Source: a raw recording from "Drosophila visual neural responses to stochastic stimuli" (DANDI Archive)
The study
The authors image neurons of the motion-detection circuit in the optic lobe of living Drosophila viewing visual stimuli, and alter ion channel expression in single cell types to ask how the timing of inputs to the direction-selective T4 and T5 cells sets the speed tuning of motion detection. Mi1 is an excitatory medulla input to T4.

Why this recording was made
It is one of many, and was not chosen for what it shows. It is a control female with no manipulation listed (Mi1_GC6f); other flies in the collection carry potassium channel manipulations in Mi1. One grayscale panel shows two-photon fluorescence (930 nm excitation) of GCaMP6f in Mi1, brighter when calcium rises. No label names the structures in view. The clip is 195 frames over 0-59.69 s, from raw frames 8217-8996 of 10105, 4 averaged per frame (about 0.31 s apart, assuming 13 Hz; the series header says 3 Hz, taken to be an error), so faster changes are blurred. Smoothed by 1 px, fixed contrast, enlarged 2x; scale not recorded; view may be rotated or mirrored. Stored frames appear already motion-corrected, which can leave black margins and jumps; no bleaching correction. What was shown during this clip, and when, is not stored. Horizontal stripes or uniform flicker are probably stray stimulus light.

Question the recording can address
Does Mi1 calcium signal change over this minute in a control fly, and if so where and when?

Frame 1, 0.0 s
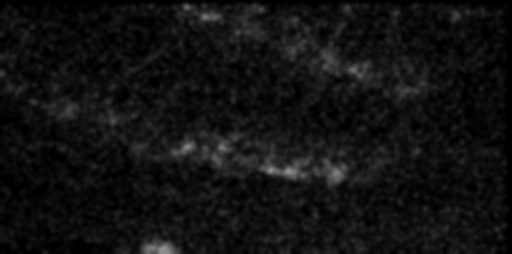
Mi1 neurons repeat once per column across the medulla, so each one reports brightness at roughly one point in visual space. From other work, Mi1 is cholinergic and ON-responding: light increments reduce glutamate release from L1, Mi1 is relieved of inhibition through glutamate- and GABA-gated chloride channels (PMC6845231), calcium enters, and its terminals in layer M10 excite T4 dendrites. Its arbors spread mainly in layers M1, M5 and M9/10, joined by a thin axon. How quickly Mi1 rises and decays, shaped partly by its potassium channels, helps set the speed T4 prefers. In this control fly those channels are unmanipulated, so the recording samples normal Mi1 calcium.

The GCaMP6f signal lies in two patchy, obliquely running bands separated by a dark zone, as expected if Mi1 arbors occupy separate medulla layers and only fine axons cross between them. Which layers these are cannot be told from this frame. Clumps along the lower band may be arbors of individual columns, and the bright object beyond it, cut off by the edge of the image, could be a cell body or another arbor. Most arbors are dim, compatible with low resting calcium, but brightness also depends on expression and focus. A single frame therefore cannot separate active columns from strongly labelled ones; changes over time must do that.

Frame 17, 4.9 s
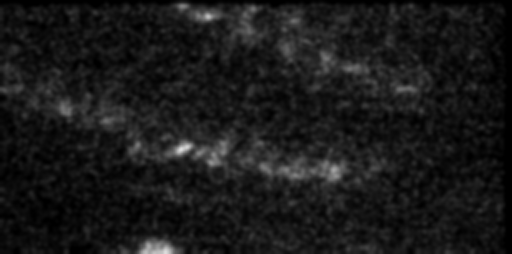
Mi1 arbors across many columns probably lost calcium together and then regained it. The GCaMP6f signal is strong between 0.6 and 1.2 s, drops by about half its height above background by 1.5 s, drifts to a low at 3.4-4.0 s, and is bright again by 4.9 s, so both the main fall and the recovery were quick and a slow drift lay between them. Both bands follow this course, and the far-end columns of the lower band brighten too, as expected if the layers hold arbors of the same cells and depolarization spreads along their axons. The same clumps fade and return in place, with the brightest arbor in the lower band changing most, so part of the patchiness is fixed arbor structure or labelling.

Such synchrony would fit a brightness change seen by many columns at once, with renewed light relieving L1's glutamatergic inhibition, but the stimulus is unknown. The object at the image edge also dims and recovers, but stays fairly bright for about a second after the arbors have dropped. If it is a Mi1 soma, it may share the calcium change with a delay. Stray light may raise the background at 4.9 s, but cannot alone explain brightening concentrated in the arbors.

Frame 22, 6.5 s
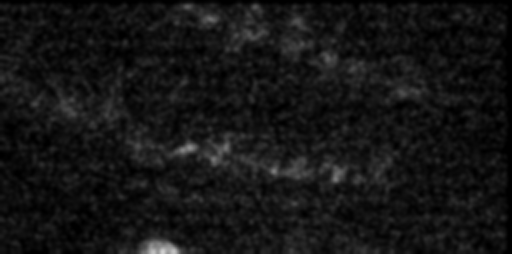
Mi1 arbors probably lost calcium again after a short plateau. GCaMP6f signal in the lower band holds near its peak from 4.9 to 5.5 s, with the brightest arbor strongest at about 5.5 s, then falls over roughly a second to a dim state by 6.5 s. The upper band fades over the same period, so arbors in both layers again change together. A fall in light would let L1 resume glutamate release and inhibit Mi1, but Mi1's response also decays under steady light: in other work it relaxes to a plateau within 2 s of a light step (PMC6845231). The stimulus is unknown, and GCaMP6f's own decay slows the apparent fall.

The object at the image edge stays bright while the arbors dim, as it also did for about a second after the earlier fall. That argues against a general drop in excitation or detection. If the object is a soma, its calcium may fall later than that of the arbors. The small shift of the tissue near 6.2 s could contribute to the late dimming, but the arbors were already fading at 5.8 s.

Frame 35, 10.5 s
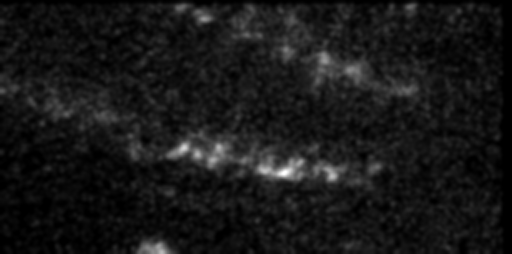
Mi1 arbors probably stayed in a low-calcium state for about three seconds, then took in calcium abruptly. GCaMP6f signal in both bands fades a little further after 6.5 s and stays weak from 7.1 to 9.8 s, with at most a slight recovery in the lower band by the end. By 10.5 s both bands are much brighter, so most of the rise took about 0.7 s, again faster than the preceding fall. Fast depolarization opening calcium channels, followed by slower calcium clearance and indicator decay, would give this asymmetry.

The rise is uneven: arbors in the middle of the lower band gain most, while those at its far end gain little. The far-end arbors did brighten at 4.9-5.8 s, so they can report calcium; a weaker input to those columns is therefore more likely than poor labelling or focus. The object at the image edge does not brighten with the arbors here, which argues against a general increase in excitation or detection. A brightness increment seen by many columns remains a plausible trigger, but is unconfirmed.

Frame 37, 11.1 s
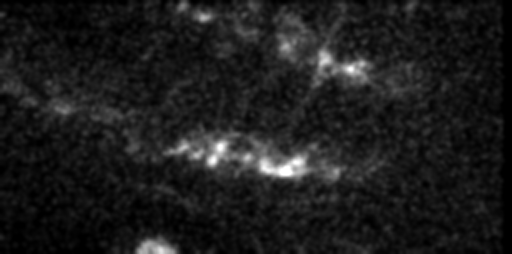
Mi1 arbors in the middle columns keep gaining calcium, and the activity becomes column-specific. GCaMP6f signal strengthens through 10.8 s to 11.1 s in the brightest arbors of the lower band and in the strongest arbors of the upper band. Neighbouring arbors toward the same end of each band stop gaining or fade slightly, so the change is no longer shared by all columns. Local inputs could split neighbouring columns in this way, as Mi1 has a small receptive field.

A thin process becomes visible running from an upper-band arbor into the dark zone toward the brightest lower-band arbors, and fainter strands appear beside it. These are probably Mi1 axons, which would support the idea that the two bands are layers of the same cells. Averaging the earlier dim frames shows the same process, faintly and in the same place, so it was already in the imaged plane and probably brightens because calcium enters it along with the arbors it joins. The object at the image edge begins to brighten about half a second after the arbors, as a soma might.

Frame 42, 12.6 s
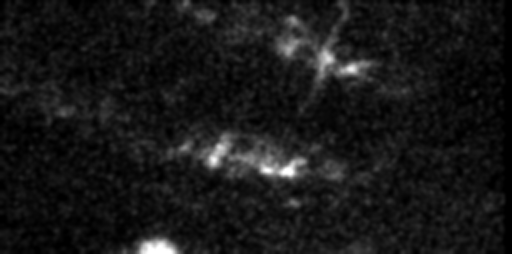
Mi1 arbors in the middle columns probably dipped in calcium, rose again and began to fall, all within about 1.5 s. GCaMP6f signal in both bands eases by 11.4-11.7 s, climbs to a shared peak at 12.3 s, then drops by 12.6 s, so arbors in the two layers again change together. The lower-band arbors outside this middle group gain little overall. This modulation on top of the 10.5 s rise could follow renewed light input to a few columns, but the stimulus remains unknown.

The thin process now continues through its upper-band arbor on both sides, as expected of a Mi1 axon giving off branches en route. If so, the upper band is unlikely to be the terminal layer M10; M5 would fit, though a cell-body fibre leaving M1 could look similar. The process stays clear at 12.6 s while the arbors dim, which would fit calcium lasting a little longer in the axon. The object at the image edge brightens strongly and also peaks at 12.3 s, then remains high at 12.6 s; a cell body of one of these active Mi1 cells could behave this way.

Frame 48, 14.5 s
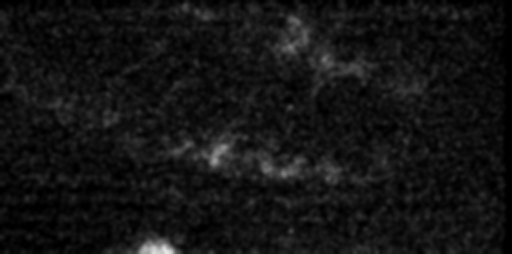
Mi1 arbors in the middle columns probably kept their calcium high for another second or so, then lost it quickly. GCaMP6f signal in the lower band eases at 12.9 s but partly recovers, staying strong until 13.8 s, so the drop at 12.6 s was not yet the final decay. Both bands then weaken at 14.2 s and are dim by 14.5 s, ending a bright period of over three seconds. The object at the image edge is still bright at 14.2 s and only begins to dim at 14.5 s, so a general loss of detection is unlikely and a delayed soma signal is possible. Renewed glutamatergic inhibition from L1 after a light decrement would fit, but so would the end of a transient response.

The two strongest lower-band arbors are not identical: one climbs back by 13.2-13.8 s, though not to its 12.3 s peak, while its neighbour stays at a reduced level, perhaps reflecting different column inputs. The thin process remains brighter than at rest throughout this bright period and fades with the arbors, which supports calcium entering this axon.

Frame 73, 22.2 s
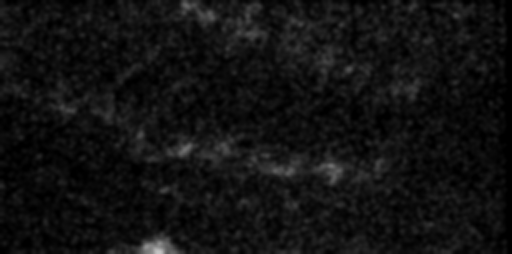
Mi1 arbors probably stayed near a low-calcium state for about five seconds, with a slight swell in the lower band around 16-17.5 s, then had a brief, modest rise. GCaMP6f signal in both bands reaches its lowest at about 19.4-20.3 s. By 20.9 s it is stronger along much of the lower band and part of the upper band, it peaks at 21.2 s, and by 22.2 s it has largely fallen again. A short light increment relieving L1's inhibition could produce this, but spontaneous fluctuation cannot be excluded.

The columns do not contribute as in the previous rise: two arbors flanking the middle group that was strongest at 11-14 s now dominate, while that group gains little. These same two arbors also led during the first six seconds, and together the dim frames still show the same arbors and thin processes as before. The change is therefore better explained by different columns being active than by a shift in focal plane; the arbors only seem to lose their shapes because they are dim. The object at the image edge rises with the arbors and stays bright as they fade at 22.2 s, again trailing them.

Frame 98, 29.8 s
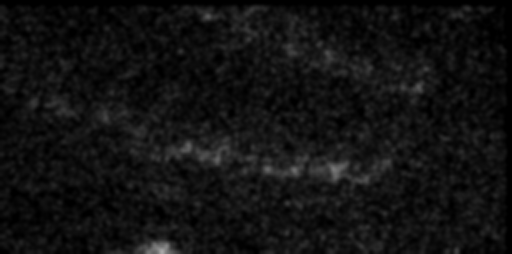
Mi1 arbors across many columns probably lost a little more calcium, then had another brief rise followed by a weaker, uncertain one. GCaMP6f signal in both bands falls from 22.2 s to a low at 24.6-24.9 s, is clearly stronger by 25.8 s, peaks by 26.2 s, and is weak again by 27.4 s. The lower band partly recovers at 28.6-28.9 s and eases by 29.5 s, a change close to the flicker between frames. The 25.8 s rise includes far-end columns and most of the upper band, so a shared input such as a light increment is plausible. It stays below the long bright period of 10.5-13.8 s.

The object at the image edge dims with the arbors by 24.6 s and recovers with them by 26.2 s, so it may share their calcium change. The two arbors that led at 20.9-21.2 s are still slightly the brightest, as they were before 10 s, which suggests stronger labelling or resting calcium in those cells. The arbors and thin processes keep their places, so nothing points to a lasting change in focal plane.

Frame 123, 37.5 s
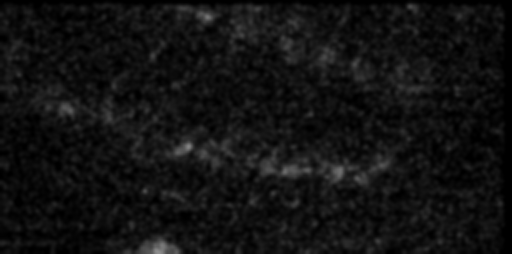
Mi1 arbors across many columns probably had another modest calcium rise, renewed about a second and a half later, then drifted back to a low level. GCaMP6f signal in both bands is stronger by 30.8-31.1 s, including the far-end columns of the lower band. It has eased by 31.4-32.3 s, recovers to a similar level at 32.6-33.5 s, and is weaker from 33.8 s. A shared light increment could explain each rise, with the falls reflecting adaptation, returning L1 inhibition or calcium clearance. The object at the image edge changes little and dims slowly toward 36 s.

From 34 to 37.5 s no shared rise stands out. At 37.5 s one far-end arbor and a few middle arbors look slightly brighter while the upper band stays weak, but this is within the flicker between frames. Faint strands in the dark zone and beyond the lower band are the same ones seen when earlier frames are averaged, so they are stable fibres at the limit of detection and need no focal shift to appear. Rises near 20.9, 25.8 and 31.1 s suggest a rhythm of about five seconds, but no comparable shared rise is clear by 37.5 s.

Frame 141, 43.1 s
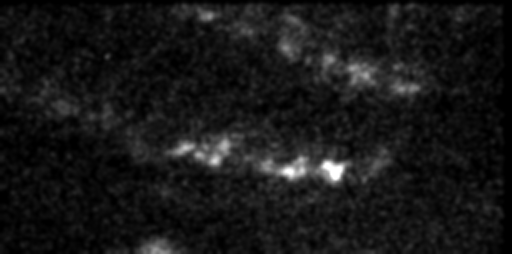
Mi1 arbors in the middle columns probably took in calcium abruptly after more than five seconds near their low level. GCaMP6f signal in both bands stays weak from 37.5 s, apart from a faint swell at 40.3-40.9 s, and reaches a low at 42.2 s. By 43.1 s the middle lower-band arbors and several upper-band arbors are far brighter, and most of the rise took only about 0.3 s. The object at the image edge rises far less than the arbors and the clumps brighten in place, which makes a focal shift or stray light an unlikely main cause.

As at 10.5 s, far-end columns gain little. They did brighten in the smaller rises at 4.9 and 25.8 s, so they are labelled and in focus; their input during this rise was probably weaker. Strong depolarization after a light increment, as L1 inhibition lifts, would fit, but the stimulus is unknown. The five-second rhythm I suggested is not supported: no comparable rise fell near 36 s, and this one is much larger than those at 20.9-31.1 s.

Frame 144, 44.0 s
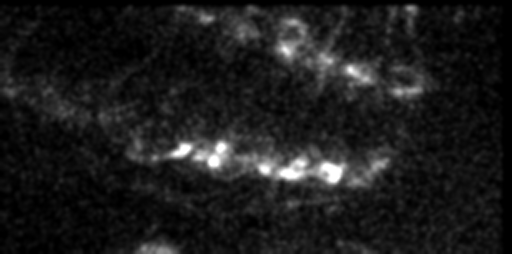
Mi1 arbors in the middle columns probably held high calcium for another second, then climbed further. GCaMP6f signal in the arbor farthest from the weak columns eases slightly at 43.4 s and clearly at 43.7 s, while the arbors nearer the weak columns keep climbing, so columns differ in timing within this rise. Both bands reach a shared high at 44.0 s. Renewed input from the lamina could drive this second step, but the stimulus is unknown. Far-end columns again gain little, and the object at the image edge stays nearly steady.

The upper-band arbors now resolve into loops around dark centres, probably branches encircling unlabelled parts of their columns. The same loops can be made out when earlier, dimmer frames are averaged, so they are lasting anatomy that higher calcium makes visible. Thin processes leave this band away from the lower band, and one crosses it toward the dark zone, supporting the idea that Mi1 axons branch there en route. Faint strands also appear beyond the lower band, running nearly parallel to it.

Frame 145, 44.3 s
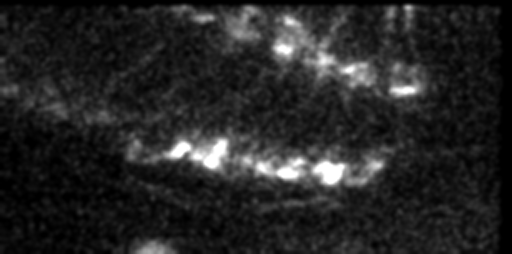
Mi1 arbors reach their highest calcium so far, with the upper band now gaining most. GCaMP6f signal rises by about half in most upper-band arbors within one frame interval of 0.3 s, and by less in the brightest groups of lower-band arbors, while far-end columns remain weak. The background also rises, so part of the step may be stray or out-of-focus light, but the upper-band gain remains after allowing for it. Continued depolarization would sustain this level; some lower-band arbors now reach the top of the display range, which hides part of their gain.

The object at the image edge rises only a little. One upper-band loop seems to fill in, but frames just before it show the same loop in place, so signal filling its centre is more likely than branches moving. The process crossing the band stays visible beside it.

A faint strand beyond the lower band, on the edge object's side, is clearer and runs nearly parallel to the layer. It is present in averages of earlier frames, so it is a real fibre. It might be a cell-body fibre, which would make the lower band M1 and the upper M5; this is still a guess, though axons continuing past the upper band on its other side fit it.

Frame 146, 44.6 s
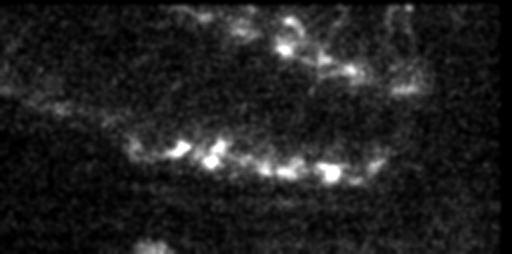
Mi1 arbors in the middle columns probably still hold high calcium, with the first loss from the peak. GCaMP6f signal falls by roughly a tenth to a fifth around the brightest lower-band arbors, though their cores stay bright, and by about a third in the last upper-band arbor, whose bright base fades. Weaker depolarization could begin this way, but the bright period at 10.5-13.8 s also contained brief dips that recovered, so one step does not establish a decay. Far-end columns stay weak, and the object at the image edge changes little.

One upper-band arbor keeps nearly all its signal and shows its curved rim while its neighbours dim, so columns may already differ in how fast they lose calcium. A short thin process below the band points into the dark zone, where an axon lies in averages of earlier frames; such faint processes flicker between single frames because they are close to the noise. The same holds for the strand beyond the lower band, which is hard to see here but is a stable fibre.

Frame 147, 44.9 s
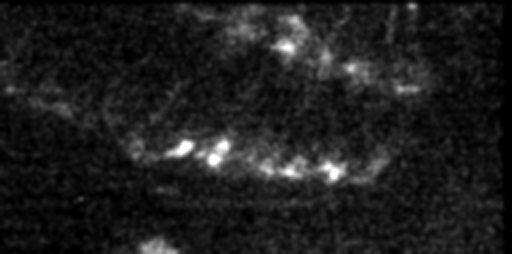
Mi1 arbors in the middle columns probably lost more calcium. GCaMP6f signal shrinks in the lower-band arbor that was largest at 44.6 s and weakens in its neighbours, and the upper band dims. The two arbor groups nearer the far end keep bright cores, so the loss is uneven and Mi1 calcium is still well above its earlier low. Weakening input or adaptation could begin this way; in other work Mi1 calcium relaxes to a plateau within 2 s of a light step (PMC6845231).

The object at the image edge brightens as the arbors dim, which argues against a general loss of detection and repeats its earlier habit of trailing the arbors. A faint oblique strand now crosses the dark zone near the far end of the middle columns. It is probably a Mi1 axon: it lies where averages of earlier dim frames show one, and it stands out about twice as strongly now, which suggests calcium in the axon itself.

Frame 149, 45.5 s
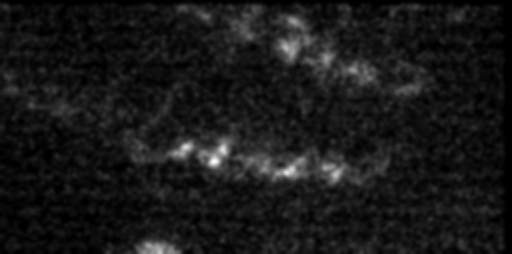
Mi1 arbors in the middle columns are now probably losing calcium together, ending about two seconds at a high level. The two groups nearer the far end weaken first, by 45.2 s, while the arbor at the opposite end of the lower band stays bright and drops only by 45.5 s. The upper band also loses its bright cores, so arbors in both layers share the fall, which makes the loss suggested at 44.9 s look like the start of a real decay. The arbors remain above their low at 42.2 s, so calcium clearance or indicator decay is incomplete.

The object at the image edge stays bright, arguing against a general loss of detection. Returning L1 inhibition or a response fading under steady light would both fit. The staggered fading probably reflects different inputs or response times among columns. The oblique strand seems to vanish at 45.2 s and return, but a process this faint cannot be followed reliably from one frame to the next.

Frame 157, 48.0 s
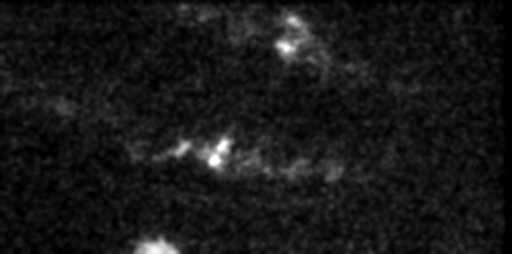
Mi1 calcium probably becomes column-specific here: most arbors keep losing calcium while one arbor in each band regains it. After a shared dimming at 45.8 s, GCaMP6f signal rises by 46.5 s in a paired clump of the lower band, among the arbors that faded first at 45.2 s, and in one upper-band arbor. Both stay bright through 48.0 s as their neighbours fade, especially toward the opposite end from the weak far-end columns. The shared decay noted at 45.5 s therefore did not continue in every column.

The line joining the two bright arbors follows a faint axon that appears in the dark zone when earlier frames are averaged, and the two arbors have risen and fallen together through the movie so far. They are probably two layers of one Mi1 cell, or of close neighbours, though the axon cannot be traced into both. Local light input to that column would fit Mi1's small receptive field. The edge object also brightens, about when this column does, so it could be the soma of such a cell. The upper loop and the other arbors keep their shapes and places, which argues against a focal shift.

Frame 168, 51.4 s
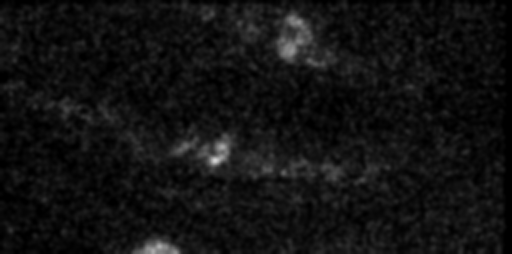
The Mi1 arbors in one small group of columns probably keep raised calcium for about three more seconds, then lose part of it, while most other columns stay low. GCaMP6f signal in the paired lower-band clump dips at 49.8 s and recovers by 50.2 s. The clump and the bright upper-band arbor then both weaken between 50.8 and 51.4 s. After the earlier bright period this indicator lost most of its signal in under a second, at 13.8-14.5 s, so several seconds of brightness need continuing calcium entry, perhaps from sustained local light input. In other work Mi1 holds a plateau during a 5 s light step (PMC6845231). Stronger labelling cannot explain it, because the same arbors are much dimmer before 43 s.

The shared final fall supports two layers of one Mi1 cell, but does not prove it. The object at the image edge stays high with these arbors and dims with them at 51.4 s, as expected if it is a soma of an active Mi1 cell. Neighbouring structures keep their places, so calcium loss is the likelier cause of the drop, although a small movement cannot be excluded.

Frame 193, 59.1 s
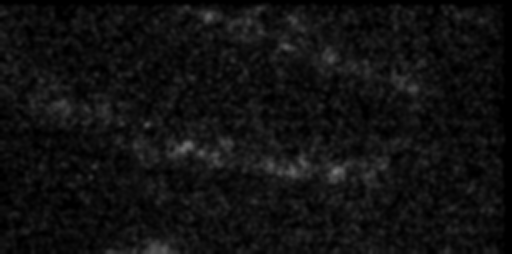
The Mi1 arbors that had stayed bright in one small group of columns lose their distinct signal here, probably through falling calcium, with some movement of the tissue. GCaMP6f signal in the paired lower-band clump fades over about four seconds and barely stands out by 55.1 s, whereas the upper-band loop brightens again at 55-56 s and disappears only by 57.8 s. This late mismatch is the one clear break in their shared course, so it leaves room for two neighbouring cells, although a tilted shift could also dim them at different times. Fading this slow is not set by GCaMP6f decay alone; calcium entry could be tapering as local drive weakens.

The object at the image edge almost vanishes and looks smeared around 56.0-56.6 s, then returns only partly, and the thin processes are harder to find at 53-57 s, so movement is a serious explanation for this stretch. By 57.5-59 s the same arbors and axons are back in their old places, dim. Lower-band arbors elsewhere, and later upper-band arbors toward the end opposite the weak columns, brighten modestly by 59.1 s. That could be a small shared calcium rise, but it is far weaker than the rises at 10.5 and 43.1 s.

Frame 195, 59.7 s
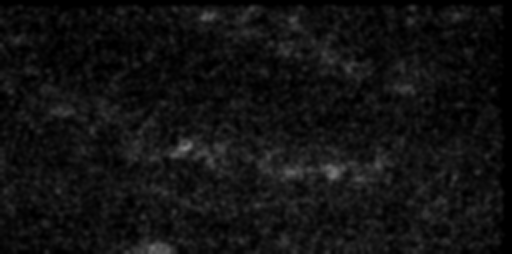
Mi1 arbors probably stay in their low-calcium state, with no shared rise or fall as the clip ends. In the lower band, GCaMP6f signal strengthens slightly at 59.4 s in the arbor toward the end opposite the weak far-end columns, while the clump nearer the weak columns fades. By 59.7 s the first eases and the second recovers. Upper-band arbors stay faint. These opposing steps are no larger than the flicker between frames, so the modest brightening noted at 59.1 s does not develop into a response like those at 10.5 or 43.1 s.

Over the minute, Mi1 calcium in this control fly very probably did change: rises at 10.5 and 43.1 s took under a second, mainly in middle columns and both bands, and lasted about two to four seconds. One small group of columns then kept raised calcium from 46.5 to beyond 51 s. Because arbors and axons kept their places while different columns brightened, these changes are mostly activity and not focal movement, except around 53-57 s. Light increments lifting L1 inhibition could drive them, but without stimulus timing this stays untested.

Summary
Mi1 neurons carry brightness signals from the lamina to T4, roughly one cell per column. From other work, a light increment relieves Mi1 of glutamatergic and GABAergic inhibition (PMC6845231), so it depolarizes and calcium enters its arbors. Here GCaMP6f lies in two bands of arbors joined by several thin axons, which stay in place through the minute. Axons also leave the upper band on its far side, and fibres and a round object lie beyond the lower band; two other control recordings show a similar layout. The lower band is therefore probably M1 and the upper M5, with M9/10 outside the field.

Calcium probably fell to a low at 3.4-4.0 s, recovered in nearly all columns by 4.9 s and fell again by 6.5 s. A large rise by 10.5 s, soon confined to middle columns, lasted with dips until about 13.8 s. Modest, widely shared rises followed near 21.2, 26.2, 31.1 and 32.6 s. A second large rise by 43.1 s peaked at 44.3 s in both bands and faded in most columns from about 44.9 s. One arbor in each band brightened again by 46.5 s; the lower one faded by 55.1 s and the upper by 57.8 s. The clip ended with most arbors dim.

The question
Largely answered: Mi1 calcium signal very probably changes, in both shared and column-specific ways. The large rises took under a second, in both bands and mainly in middle columns. Far-end columns hardly joined them, although they brightened at 4.9 s. Focus does not explain this: averages of dim and bright periods show the same arbors, loops and axons, and only around 53-57 s does the structure weaken as if the tissue moved. Upper and lower arbors pair by column, following one another closely (correlations 0.90-0.96), and an axon between one such pair brightened with it at 11-14 s. Bleaching cannot explain the repeated recoveries. The movie cannot say whether light drove these changes, because stimulus timing is missing, nor measure Mi1's fast kinetics.

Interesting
1. Different columns lead different rises: two middle groups dominate at 11-14 s while their flanking neighbours gain little, those neighbours lead at 21.2 s, and nearly all middle columns join at 44 s. Mi1 cells probably received different local inputs. Confidence is moderate to high that the difference is real, and low for its cause; receptive-field mapping with known stimuli would test it.

2. One lower-band clump and its upper-band partner stayed bright from 46.5 to about 51 s while neighbours dimmed, far longer than the fall seen at 13.8-14.5 s. Calcium entry probably persists in single columns, in line with the plateau Mi1 shows during a 5 s light step (PMC6845231). Confidence is moderate; repeated local flashes with voltage imaging could show whether depolarization persists.

3. The edge object often trails the arbors: it brightens strongly at 11-12.3 s, fades after them at 14.5 s, hardly responds at 43-44 s, and is bright while only one column is active at 46.8-51 s. It may be the soma of a Mi1 cell in or near that column, with slower calcium than the arbors. Its identity is a guess, and the image border cuts it off; single-cell labelling with paired soma and arbor imaging would resolve it.

